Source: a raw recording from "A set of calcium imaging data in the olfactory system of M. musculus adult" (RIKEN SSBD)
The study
In vivo two-photon GCaMP imaging of the adult mouse olfactory system, covering sensory neuron cell bodies, their axon terminals in olfactory bulb glomeruli, and mitral/tufted cells. The collection compares activity during nasal airflow and during odors at several dilutions.

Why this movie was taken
It is trial 2 at airflow rate 50 (probably mL/min) in field posterior3, one of repeated trials at rates 50 to 300 in this field. GCaMP (variant not recorded) reports calcium in olfactory sensory neuron axon terminals in glomeruli. Both panels show the same 509 x 509 µm field (1.99 µm per pixel). Left, gray: fluorescence. Right: dF/F against the mean of 0-9 s; black no change, red +12%, yellow +32%, white +60% or more, blue -10%, cyan -20%. There are 104 frames, 0.429 s apart, 0.0 to 44.2 s, each a 3-frame running mean. Stimulus times are not recorded; an onset near 13 s is only inferred from other sampled trials, and the end is unknown. There is no motion or bleaching correction. The scan is too slow to resolve sniffs, and fast flicker or banding may be aliasing. The recording was not chosen for its content and may be uneventful.

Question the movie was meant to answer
Does calcium in the sensory axon terminals change during nasal airflow at this rate, and if so, where and when?

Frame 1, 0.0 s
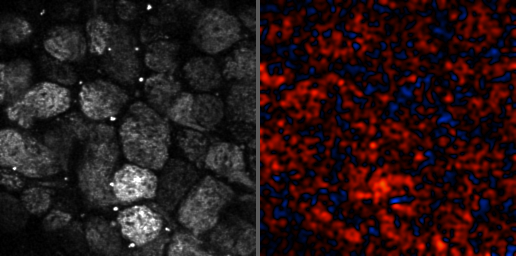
This is the glomerular layer of the olfactory bulb, where each rounded profile, tens of micrometres to over 100 µm across, is a glomerulus packed with sensory axon terminals. From other work, sensory neurons expressing the same odorant receptor converge on one or a few glomeruli per bulb, so each profile reads out roughly one receptor type. Spikes arriving from the nose open presynaptic calcium channels, calcium triggers glutamate release onto mitral, tufted and periglomerular cells, and GCaMP reports that calcium. The dark gaps between glomeruli probably hold unlabelled periglomerular cells and vessels. Airflow may drive these axons without added odor, because many olfactory sensory neurons also respond to mechanical pressure; trace odorants in the air are an alternative.

The terminals now appear to be at rest. Two adjacent glomeruli are much brighter than the rest, which could mean higher tonic calcium, more GCaMP or better focus. Most dF/F is weak mottling, as expected from noise, with a slight overall positive bias that could reflect early bleaching or drift. One of the bright glomeruli and the edge of its neighbor sit modestly above their baseline mean, possibly spontaneous or breathing-linked input, but paired gain and loss along its border suggests small tissue movement contributes.

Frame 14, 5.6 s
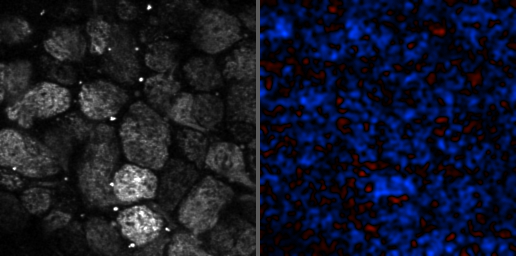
The sensory terminals still look unstimulated, with no glomerulus breaking away from the rest. Instead, fluorescence sags slightly across nearly the whole field, staying just above the baseline mean until about 2.6 s and falling a few percent below it by 3.9 s. Because terminals of many receptor types and the gaps between them dip together, a shared cause is likelier than receptor-specific input: slight focus or excitation drift, or perhaps a fall in breathing-linked drive common to many axons. The fairly quick step argues against smooth bleaching alone.

The two bright glomeruli swing most clearly, both above their mean at 0.9 s and below it at 4.7 s; by 5.6 s the lower one is nearer its mean while the upper stays low. Their tonic calcium may be relaxing after weak spontaneous firing, but their strong signal also makes a shared drift easier to see. Both phases lie inside the 0-9 s reference window, so the dip is relative and is not evidence of inhibition.

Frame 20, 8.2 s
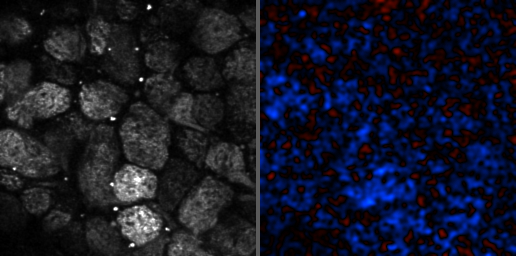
The sensory terminals remain near rest, and no glomerulus holds a rise of its own. The shared dip lifts by about 6.4 s, and most of the field hovers around its baseline mean until 7.3 s. A weaker, patchier dip returns by 8.2 s. This reversal weakens the earlier idea of tonic calcium simply relaxing and makes bleaching an unlikely main cause; slow, breathing-linked drive seen through the coarse sampling, or small focus changes, fits better.

The upper bright glomerulus follows this cycle, low at 5.6 s, near its mean at 6.4-7.3 s and low again at 8.2 s. The second dip spills into the elongated glomerulus beside it, and glomeruli on the far left also sag. Because terminals of different receptor types dip together, a common influence is likelier than a receptor-specific loss of input. A brief gain at the rim of the lower bright glomerulus includes a neighboring bright speck, so slight tissue movement probably contributes.

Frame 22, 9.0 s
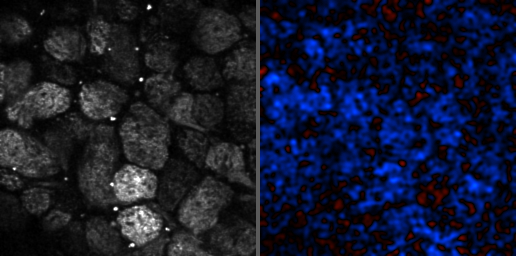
The sensory terminals still show no sign of being driven. The weak dip becomes more widespread, reaching the large central glomerulus and more of the glomeruli on the left by 9.0 s. It does not yet lift from the upper bright glomerulus, which stays about 5% low; only the lower end of the elongated one beside it eases. Because the dip spreads while it persists where it began, it is not a loss of calcium confined to one receptor type. Terminals of many receptor types sag by only a few percent, along with the spaces between them, which still favors a shared influence such as slight focus change or slow breathing-linked drive.

One faint exception appears in these frames: the lower part of the dim glomerulus between the upper bright one and the large glomerulus to its right sits about 1% above its baseline mean. Weak spontaneous firing in some of its axons is possible, but the patch does not fill the glomerulus, and noise or tissue movement weighs heavily on such dim terminals. It is not convincing as a response.

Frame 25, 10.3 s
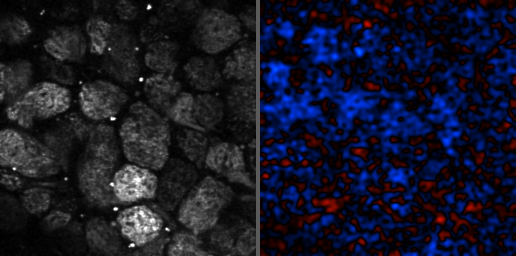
The sensory terminals still show no receptor-specific activation, but the shared dip is no longer uniform. From about 9.9 s it eases across glomeruli in the lower half of the field, which hover around their baseline mean, while many in the upper half, and the upper part of the large central glomerulus, stay a few percent low. This division cuts across glomeruli instead of following their borders, so it probably reflects a slight tilt or focus change of the tissue, or breathing-linked fluctuation sampled at different phases by the slow scan, more than calcium set by receptor identity.

Weak gains persist near the lower end of the elongated glomerulus, partly in the dim gap beside it, and at the edges of the large lower-right glomerulus. The patch in the dim glomerulus lasts to 9.9 s, then fragments without filling it. Both patterns weaken the case for local spontaneous firing and favor movement or noise, although faint axonal activity cannot be excluded.

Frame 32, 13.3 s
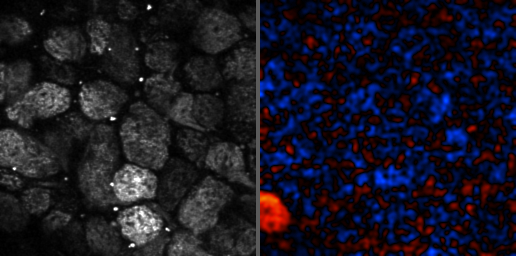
The first receptor-specific response appears: axon terminals in one dim glomerulus, cut off by the lower left edge of the field, load with calcium. They show no gain at 12.9 s, but by 13.3 s the visible glomerulus averages about 11% above baseline, approaching 20% along its upper rim, and the gain stops sharply at its border. Movement or drift would not fill one glomerulus so selectively, so its axons have probably begun firing together and opening presynaptic calcium channels. The three-frame average probably understates the early rise.

The timing fits the inferred airflow onset near 13 s, and this glomerulus responds at the same moment in other airflow trials of this field, which makes a spontaneous burst unlikely. These neurons may sense the pressure or a trace odorant carried in the air; the response cannot separate the two.

Its neighbors show no comparable rise. The upper-field dip had largely faded by 12.0 s, supporting a shared fluctuation, while the upper bright glomerulus again sits slightly low.

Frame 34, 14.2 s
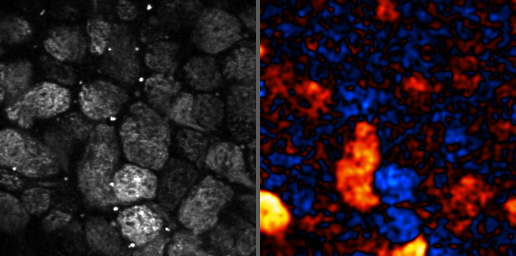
The airflow response is spreading: axons of several receptor types now load their terminals with calcium, which fits a common stimulus from the nose. The lower left glomerulus climbs to about 35%. The elongated glomerulus beside the upper bright one joins at 13.7 s and reaches about 16%, while one at the bottom edge passes it, at about 35%. Small glomeruli cut off by the left and right edges also join, at about 13-14%. Weaker gains appear in the large lower-right glomerulus and several others by 14.2 s. The stagger may reflect different receptor sensitivities or firing rates, but the running average blurs onsets and makes the rises look more gradual.

The two bright glomeruli fall by about 6-8%, largely within their own borders, even as terminals touching them rise. This now looks more receptor-specific than the earlier shared dips. Their tonic firing may be dropping, or local interneurons may be inhibiting calcium entry through presynaptic GABA-B receptors, a mechanism established for these axons in other work [PMC10733964]. Focus change remains possible, since the upper one was already low.

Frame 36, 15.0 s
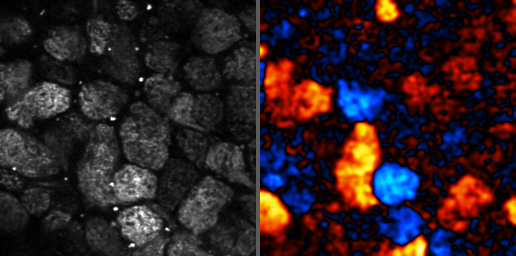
Nasal airflow now appears to push sensory axons in opposite directions according to glomerulus. Calcium keeps building in the elongated glomerulus and in small ones at the top and right edges, to about 25-30%, while two neighbors on the upper left and the large lower-right glomerulus reach about 10-16%. The bottom-edge glomerulus is still near 35%. The lower left one, first to respond, has peaked and falls from about 35% to 27% by 15.0 s. Its axons may be adapting, or calcium clearance may be overtaking entry.

The upper bright glomerulus deepens to about -16%, and the one just above the elongated glomerulus to about -12% across most of its area. The lower bright one stays modestly low. Such border-limited losses beside rising terminals make focus change a weaker explanation than before. These terminals probably had tonic calcium to lose: sensory neurons fire at rest at receptor-specific rates in other work [PMC13116878], so airflow may lower that firing, or presynaptic inhibition may be limiting calcium entry. The large central glomerulus barely changes, so the effect is not global.

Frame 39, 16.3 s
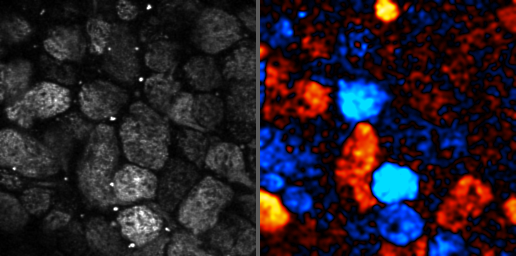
Sensory axons in several glomeruli are already losing their early calcium rise, while suppressed ones keep falling. The elongated glomerulus drops from about 26% to 13%, the upper-left pair fades, and the responding glomerulus at the bottom edge collapses from about 35% to 6%. The small top-edge glomerulus, still near 36%, and the lower left one, near 26%, hold up best; the right-edge and large lower-right ones ease. Different receptor types therefore seem to adapt at different rates, with phasic axons probably firing less as calcium is cleared.

The upper bright glomerulus now sits at or beyond the -20% display limit nearly throughout, and the one above the elongated glomerulus reaches it in its core. The lower bright one deepens to about -10%, as does a second glomerulus on the bottom edge, and weaker losses spread through several glomeruli on the left. Suppression that grows as excitation wanes is what reduced tonic firing would give, with calcium and GCaMP relaxing slowly to a lower level. Slow GABA-B inhibition could also outlast its trigger. The sustained rises argue against a field-wide focus change, though slight drift may add to the weakest dips.

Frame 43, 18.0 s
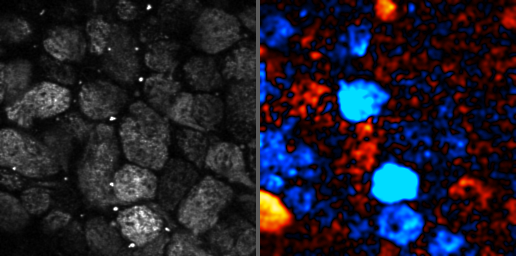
Sensory axons are separating into transient and sustained responders, while suppression holds or widens. Calcium in the elongated glomerulus falls to a patchy 5% or so, the right-edge one drops below 10%, the large lower-right one keeps a gain mainly along its upper part, and the small top-edge glomerulus, which had held up, drops to about 20%. The lower left glomerulus instead climbs back from about 25% to nearly 30%, so its axons probably keep firing and may even be recruited again after their early dip. This second climb argues against the airflow simply having ended; adaptation at different rates in different receptor types fits better.

Loss beyond -20% now fills most of the glomerulus above the elongated one, and a small glomerulus near the top falls to about -7%. The upper bright one is past the display limit, where its raw fluorescence keeps dropping, to nearly -30%, while the lower bright one reaches about -11%. Neither deep loss follows a rise in the same glomerulus. That weakens GABA-B inhibition triggered by their own axons, and other work finds such inhibition largely confined within a glomerulus [PMC7335155], so reduced tonic firing is the simpler reading.

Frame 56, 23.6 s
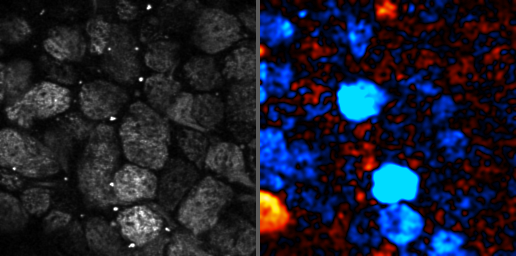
Sensory axons are settling into a steady pattern in which excitation runs down while suppression persists. The large lower-right glomerulus loses its remaining gain by about 20.6 s, and the elongated one holds roughly 5% until 21.9 s, then breaks into faint patches by 23.6 s. The lower left glomerulus tops out near 30% around 19-21 s and eases to about 24%, and the small top-edge one settles near 14%. Airflow is therefore probably still on, with continued firing replacing cleared calcium in these tonic responders while other receptor types adapt.

Both strongly suppressed glomeruli remain past the -20% limit as the elongated glomerulus between them fades. Raw fluorescence puts the upper bright one near -30% and shows the other still deepening, to about -26%. This further weakens lateral inhibition from that neighbor and favors lasting loss of tonic firing, though slow inhibition from elsewhere remains possible. The lower bright glomerulus deepens slightly, to about -14%, and a second one on the bottom edge to about -15%. A glomerulus near the upper left edge falls to about -10% by 18.9 s and stays low; slow drift may contribute to the weaker losses.

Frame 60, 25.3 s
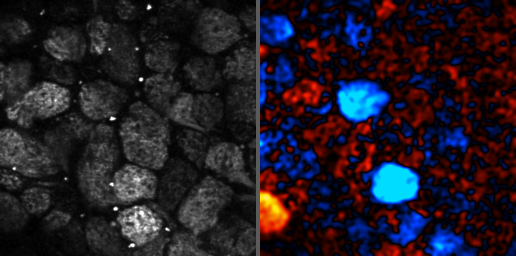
Airflow has probably just ended, because terminals of many receptor types change course together near 24 s. The lower bright glomerulus recovers from about -14% to -4%, and weak losses on the left shrink; one small glomerulus at the left edge flips from -8% to about +5%, a possible rebound as tonic firing resumes. The responding glomerulus at the bottom edge, which had sunk slightly below baseline, also turns positive. Meanwhile the small top-edge glomerulus halves from about 15% to 7%. Excitation and suppression relax at once, as expected when a common drive is removed, and at a stronger flow in this same field driven terminals collapse at this moment.

The two deeply suppressed glomeruli begin recovering together. The one above the elongated glomerulus leaves the -20% limit by 24.5 s; the upper bright one still looks pinned there, but its raw fluorescence climbs from about -29% to -25%. Resumed tonic firing or fading presynaptic inhibition would both fit. The lower left glomerulus eases only slightly, to about 22%, so its calcium outlasts the probable stimulus. Faint gains elsewhere suggest a small shared upward drift, too weak to explain these changes.

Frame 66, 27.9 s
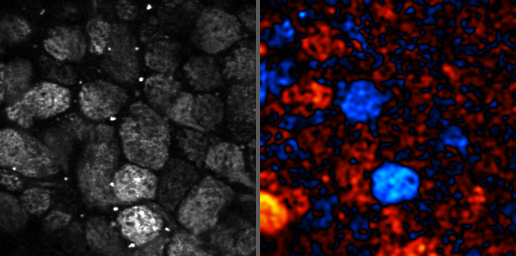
The suppressed axon terminals keep regaining calcium, and the two deepest recover in parallel. The one above the elongated glomerulus rises to about -11% by 27.0 s and -9% by 27.9 s. The upper bright glomerulus leaves the -20% limit only around 26.2-26.6 s and reaches about -14%. Its apparent lag comes from a deeper fall hidden by that limit: its raw fluorescence turned upward at about the same time as its neighbor's. A suppressed glomerulus at the bottom edge also climbs from about -12% to just above baseline, and the lower bright one sits about 4% above its mean.

The gradual return fits tonic firing resuming after airflow while calcium rebuilds, or slow presynaptic inhibition wearing off. The lower left terminals still average about 22%, so these axons either keep firing after the probable offset or relax unusually slowly.

New gains appear too. The bottom-edge glomerulus that responded early and then fell below baseline reaches about 13%, and two upper-left glomeruli reach 6-7%, against a field-wide bias near 1%. They could be rebound firing as the flow stops; the elongated glomerulus, at about 5%, is less certain.

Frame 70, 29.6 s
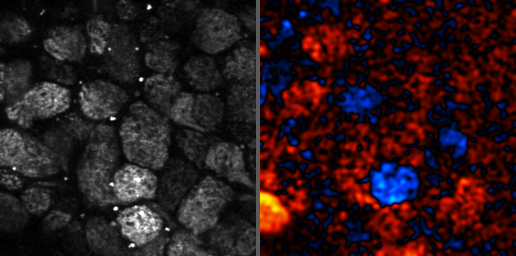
The two strongly suppressed sets of axon terminals keep regaining calcium. The upper bright glomerulus rises from about -14% to -9%, and the one above the elongated glomerulus from about -9% to -4%. Both rise within their own borders, which still fits tonic firing resuming or presynaptic inhibition fading. A small dim glomerulus to the right of the large central one does not share this recovery: it stays about 5% low. A single shared upward drift therefore cannot account for everything.

The large lower-right glomerulus, an early responder that had returned to baseline, regains roughly 5-8%, mostly in its upper right part from 28.8 s. Its axons may be firing weakly again, but the mild positive bias across the field makes that uncertain. The lower left terminals barely change, at about 21%. With airflow probably over, that persistence points to after-discharge, a lingering odorant or very slow relaxation more than to continued drive.

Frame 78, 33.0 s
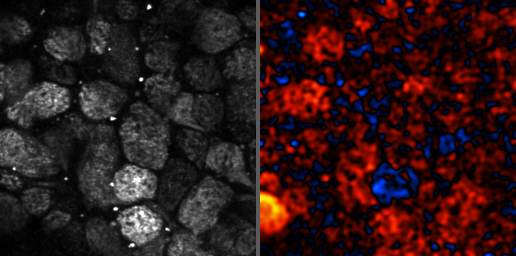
The suppressed axon terminals come close to their resting calcium, but in a stall and then a step. The upper bright glomerulus holds near -8% until 31.8 s, then rises to about -3% with patches at baseline by 33.0 s. The one above the elongated glomerulus stays near -5% around 31 s and is back near baseline by 32.6 s. Most of the field sags and lifts at the same times, so a shared fluctuation, from focus or breathing-linked drive, is probably superimposed on slower recovery of tonic firing or fading presynaptic inhibition.

The large lower-right glomerulus also weakens and returns with the field, so its earlier regain now looks less like renewed firing. Two upper-left glomeruli keep patchy gains of about 5-9% throughout. Only one of them belonged to the pair that rose early; the other, just above it, had barely responded, while the early pair's second member sits near baseline. This late pattern is therefore not a simple return of the first response.

The small dim glomerulus right of the large central one becomes less coherently low. The lower left terminals stay near 20%, still far outlasting the probable airflow.

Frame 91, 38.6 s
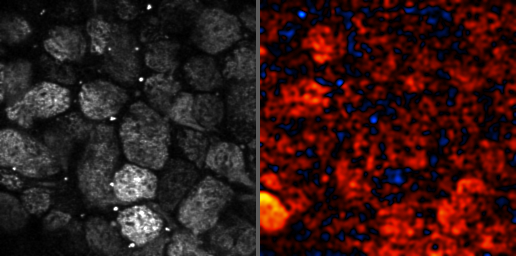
The suppressed axon terminals are almost back at resting calcium. The glomerulus above the elongated one stays near or just above its baseline mean, and the upper bright one reaches its baseline mean by 34.8 s, sags to about -3% at 35-36 s, then recovers to a small residual patch by 38.6 s. This slow tail still fits tonic firing resuming or presynaptic inhibition fading, with a small fluctuation on top.

The lower left terminals average about 20% with little decline. Calcium and GCaMP normally relax within a few seconds of firing stopping, so these axons probably still fire, through after-discharge or a lingering stimulus; a lasting focus offset is less likely at this size.

The large lower-right glomerulus holds a steady 6-7%, against a field bias of 2-3%, so weak continuing activity is possible but drift contributes much of it. The small dim glomerulus right of the large central one has not fully recovered: part of it stays low until 37.8 s.

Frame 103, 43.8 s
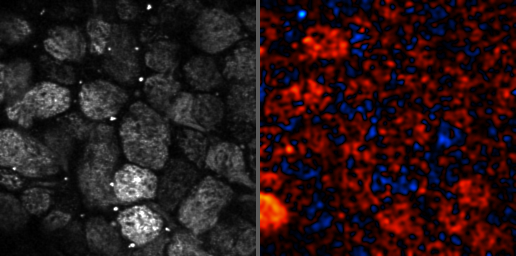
The sensory axons end the recording close to rest, except in the lower left glomerulus, whose calcium is now easing slowly from about 20% to 16%. A gain lasting some 30 s, about 20 s beyond the probable end of airflow, far outlives normal GCaMP decay, so these axons probably kept firing; whether lingering odorant or after-discharge drives them remains unsettled.

The lower bright glomerulus, suppressed earlier, keeps a patchy gain of about 5-9%, possibly a weak rebound as tonic firing resumes. It and the large lower-right glomerulus fade around 40.3 s, return by 42.1 s and weaken again together, which suggests a common fluctuation on top of any weak firing. Of the two weakly raised upper-left glomeruli, one slips from about 10% to 6% and the other holds 7-8%, so they do not follow that cycle.

The upper bright glomerulus is not steadily recovered: it rises to 2-3% near 41-42 s, then patches near -5% return by 43.8 s. The small dim glomerulus right of the large central one dips again from about 42 s. Noise or focus could explain both, as the field slips at the same time.

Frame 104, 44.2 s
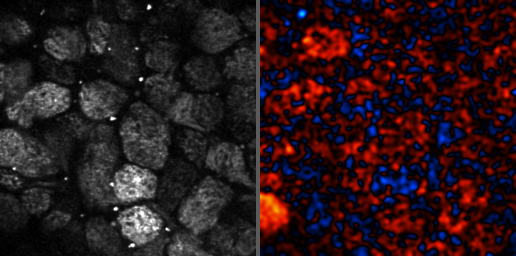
The sensory terminals barely change over this last step, and consecutive frames share data through the running average, so persistence here adds little. The lower left glomerulus holds about 16%, so its axons probably still fire as the recording stops. The upper bright glomerulus keeps a patchy dip averaging about 3%, so its recovery is incomplete or fluctuating. The small dim glomerulus right of the large central one also stays low; because its dip has returned to the same place several times, pure noise is less likely than I last suggested, though focus change is not excluded. Weak gains in the lower bright and large lower-right glomeruli break up further.

Overall, from about 13 s, terminal calcium rose in some glomeruli, transiently or for some 30 s, and fell for over 10 s in others, with many glomeruli changing course together near 24 s. That fits receptor-specific responses to about 10 s of airflow, but cannot separate pressure from odorants, or reduced firing from presynaptic inhibition.

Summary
Sensory axons that share an odorant receptor converge on a glomerulus, and spikes arriving from the nose open presynaptic calcium channels that drive glutamate release. GCaMP reports that calcium. Until about 12.9 s the terminals only fluctuated together by a few percent, probably from focus or breathing-linked drive. At 13.3 s the lower left glomerulus began loading with calcium, reaching about 35% by 14.2 s. The elongated, top-edge, bottom-edge, right-edge, upper-left and large lower-right glomeruli followed within about 2 s, then mostly declined, the bottom-edge one within 2 s, as expected if their axons adapt.

Over the same period, the upper bright glomerulus and the one above the elongated glomerulus lost about 30% and 26% of their signal, and the lower bright one about 15%. Tonic firing probably fell, or presynaptic inhibition limited calcium entry. Near 24 s excitation and suppression relaxed together, so the airflow probably lasted about 10 s. Recovery was nearly complete by 33-39 s, with small residual dips. The lower left terminals still held about 16% at 44.2 s, so their axons probably kept firing.

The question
Largely answered. Terminal calcium clearly changes, in both directions and in particular glomeruli. The rises begin in the 13.3-15.0 s frames, and the 18.0 s frame shows a strong gain at lower left beside two deep losses that stop at glomerular borders. Many glomeruli change little. At 10.3 s the pattern is weak and crosses borders, so drift or movement cannot easily explain what follows. Three other trials at this rate show the same onset, the same main risers and the same two deep losses; a trial at rate 300 drives more glomeruli and shows driven terminals collapsing near 24 s.

Attribution to airflow is therefore well supported, although onset and end are inferred and there is no no-flow control. Pressure and trace odorants cannot be separated. The weak gains at 29.6 and 44.2 s remain ambiguous.

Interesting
1. Calcium falls for over 10 s in selected glomeruli, including the two with the brightest resting signal. Their axons may fire tonically and be silenced by airflow, or be inhibited presynaptically. The losses do not follow a rise in the same glomerulus, and GABA-B inhibition of these axons is reported to be largely confined within a glomerulus [PMC7335155], which favors reduced firing. I am confident of the loss, not of its cause. Blocking GABA-B receptors while recording sensory neuron firing would separate these.

2. The lower left terminals dip after their first peak, climb again to 30% near 20 s, and stay raised some 20 s after the probable end of airflow. This tail is not fixed: one other trial at this rate keeps about 13%, two fall below 5%, and at rate 300 the same terminals turn to deep suppression after a brief rise. Slow adaptation, lingering odorant or after-discharge could contribute. Logged flow times, filtered air and an odor-transduction block would help.

3. Weak gains appear after about 24 s. They include a small left glomerulus and the lower bright one, both suppressed during flow, the early bottom-edge responder (13% at 27.9 s), and two upper-left glomeruli, only one of which rose early. Rebound firing is possible and the small left one repeats in other trials, but confidence is low because the field drifts too. Motion-corrected averages across trials, with breathing recorded and faster scanning, would test it.

